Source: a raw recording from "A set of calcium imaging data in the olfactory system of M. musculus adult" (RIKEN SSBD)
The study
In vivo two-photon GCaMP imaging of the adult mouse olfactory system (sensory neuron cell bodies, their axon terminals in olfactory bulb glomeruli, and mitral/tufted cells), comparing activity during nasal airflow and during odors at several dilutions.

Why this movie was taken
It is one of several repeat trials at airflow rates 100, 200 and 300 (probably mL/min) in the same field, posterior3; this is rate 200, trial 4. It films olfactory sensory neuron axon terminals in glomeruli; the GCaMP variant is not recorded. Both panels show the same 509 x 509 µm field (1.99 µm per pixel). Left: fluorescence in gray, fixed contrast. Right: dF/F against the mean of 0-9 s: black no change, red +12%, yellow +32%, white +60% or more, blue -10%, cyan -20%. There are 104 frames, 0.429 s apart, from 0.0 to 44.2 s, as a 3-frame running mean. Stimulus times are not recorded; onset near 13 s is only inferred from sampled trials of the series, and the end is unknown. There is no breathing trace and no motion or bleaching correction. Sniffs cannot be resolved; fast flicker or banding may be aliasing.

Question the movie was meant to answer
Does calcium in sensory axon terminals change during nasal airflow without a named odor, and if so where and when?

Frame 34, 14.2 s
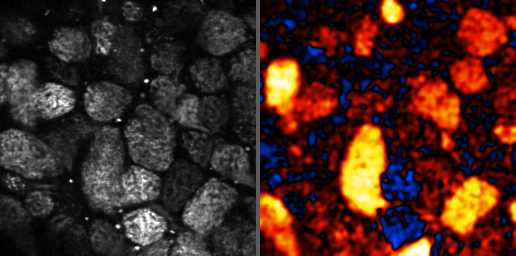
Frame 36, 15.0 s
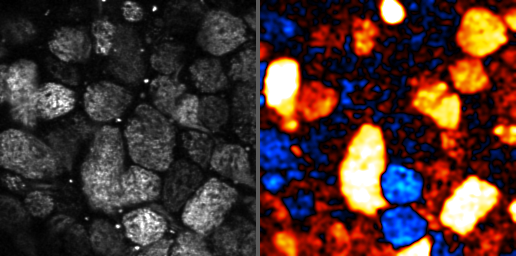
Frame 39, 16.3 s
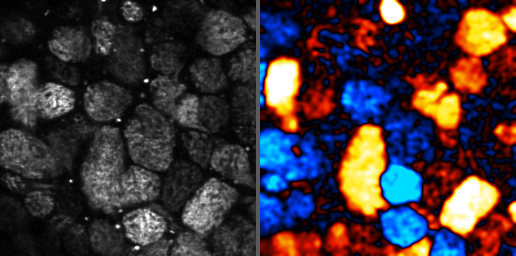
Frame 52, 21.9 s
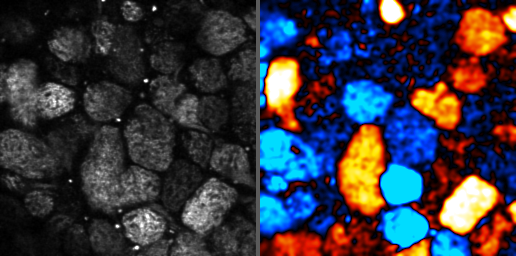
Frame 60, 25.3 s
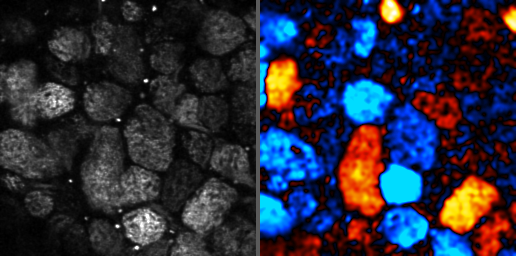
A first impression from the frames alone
Sensory terminals in touching glomeruli change calcium in opposite directions, with a sharp border. Seen: the long glomerulus rises to just above 50% while its bright neighbour starts falling at 14.2 s, one displayed frame after the long one rose. The neighbour reaches about 20% below baseline by 16.3 s and passes the display limit, perhaps reaching 30%. My notes record the same signs in all four other trials checked. Known: sensory neurons fire spontaneously and with breathing, and GABA-B and D2 receptors on their terminals restrain calcium entry. Inference: a drop this large needs substantial resting calcium to lose, so these axons probably carry strong tonic input that airflow removes in the nose or that is inhibited presynaptically. The large glomerulus on the other upper flank also adjoins the long one but dips late and only by almost 10%, so adjacency alone does not predict suppression.

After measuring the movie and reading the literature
Air makes touching smell inputs change oppositely
When air with no named odor flowed through one mouse's nose, calcium in one cluster of smell-nerve endings rose while in a bright cluster touching it calcium fell by about a third, in six of six trials of the same field; why it falls was not tested.

What could not be tested comes first: no no-flow sham, purity record for the air, breathing trace, drug block or calcium-insensitive channel exists here, and all movies show one field of one mouse. The cause of the drop is therefore inference.

What is seen: sensory axons with the same receptor gather in one glomerulus. Two touching glomeruli change in opposite directions in 6 of 6 trials. The long one rises from 13.7 s and peaks at 15 s. The bright one on its lower flank falls from about 14.2 s, loses roughly a third by 22 s and recovers after 23-24 s, when flow apparently stops. On the movie's color scale the changes are about +55 to 58% and -32 to -36%; the display hides the drop beyond -20%.

The drop is 12-28 times baseline noise and visible in the unnormalised frames. Drift is 0.4 pixel or less. Fine texture dims in proportion and returns, while the brightest puncta, partly clipped, stay level; dim puncta are too noisy to help. Frame averaging could shift timing slightly, not create opposite signs.

Does touching matter? Probably not. Over 29 regions, opposite-sign close pairs are no commoner than chance in any trial, and in four of six trials the more suppressed regions lie farther from excited ones; the two low-flow trials show no trend. The drop has no gradient toward the long glomerulus and does not track its strength, though six trials are few.

The account I favor, at 55%, is that each receptor type meets airflow in its own way and that these axons lose ongoing calcium at the nose. Seven of 29 regions are suppressed in every trial and none changes sign. Suppressed ones tend to be bright at rest, but one bright region is not suppressed and brightness also reflects indicator level. Against a purely nasal account, the glomerulus below is suppressed more as flow rises (-15, about -23, -36%), as bulb-wide inhibition would produce, and it starts at or before the excited one in three of six trials. Presynaptic inhibition stays at about 28%; odor content of the air cannot be excluded.

The nearest paper I opened already shows positive and mildly negative sensory-input responses to clean flow and pressure (PMC6768483), and basal glomerular activity that depends on the nose is in print (PMC13116878). The likely source, Iwata 2017, was unavailable, so suppression may be plotted there. What remains as possibly new is the size of the loss and the pairing of a flow-independent with a flow-graded suppressed glomerulus, the highest rate resting on a single trial.

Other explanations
1. Presynaptic inhibition in the bulb (GABA-B/D2) of ongoing terminal calcium: about 28%. A local effect of touching L is disfavored (no scaling, gradient or enrichment of opposite pairs). A diffuse or intraglomerular form is not excluded: B scales with flow and N trails L. PMC7335155 cites McGann 2005 as intra- not interglomerular. Untested without blockers or soma imaging.
2. Odor content of the air (diluting a background agonist, or carrying an antagonist): about 14%. Air purity is not recorded; untestable.
3. Change in breathing-driven input at flow onset: a version of the main explanation; no breathing trace, untestable.
4. Focus, drift, bleaching, hemodynamic or pH change: about 3%. Texture scaling, recovery and one-glomerulus boundary argue against; no reference channel.

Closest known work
Nearest: PMC6768483 (opened), mouse OSN GCaMP6f, wide-field. Same: clean-air flow or vacuum changes give positive and negative OSN glomerular responses, including 'mild response suppression' in the dorsal bulb. Differs: sign depends mainly on pressure sign and bulb region; in the passages read there is no touching opposite pair and no loss of about a third.
PMC13116878 (opened): stable glomerulus-specific basal calcium, reduced by nasal TTX, OSN ablation and nostril plugging; some glomeruli rose or fell slightly across the clean-air and odor manipulations. Differs: awake mice, mixed OSN and bulb-cell signal, clean air not significant.
PMC7335155 (opened): OSN terminals and somata with odors; inhibitory responses easier to detect in glomeruli than somata. Differs: odors.
PMC6597857 (opened): clean-air inhalation suppresses some tufted cells; output cells.
PMC12506969 (opened): airflow discrimination and bulb inhibition.
Not opened: Iwata 2017 (not found), PMC6596515 Wu 2017 (unavailable), McGann 2005 and Inagaki 2020 (cited by PMC7335155).
Left as possibly new: the size of the loss, and one suppressed glomerulus that does not vary with flow beside another that does.

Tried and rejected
Focus, drift, bleaching: rejected. Adjacency as cause: opposite-sign close pairs not enriched in 6/6 trials, permutation of 29 ROI labels, centers within 55 px; no gradient in N; no trial-by-trial scaling. Gray panel as absolute dF/F: rejected. Rate-100 fits of R's decay and one UL fit failed and were not used. Spatial ROIs are hand-placed circles, so adjacency is approximated by center distance. Two extra searches returned nothing because the limit was reached. The first script failed on an import.
Could processing have made it? The 3-frame running mean can only blur timing, 4-um blur can only soften the border, dF/F normalisation cannot invert a sign seen in raw gray frames. Clipping hides part of both changes. No projection is involved.

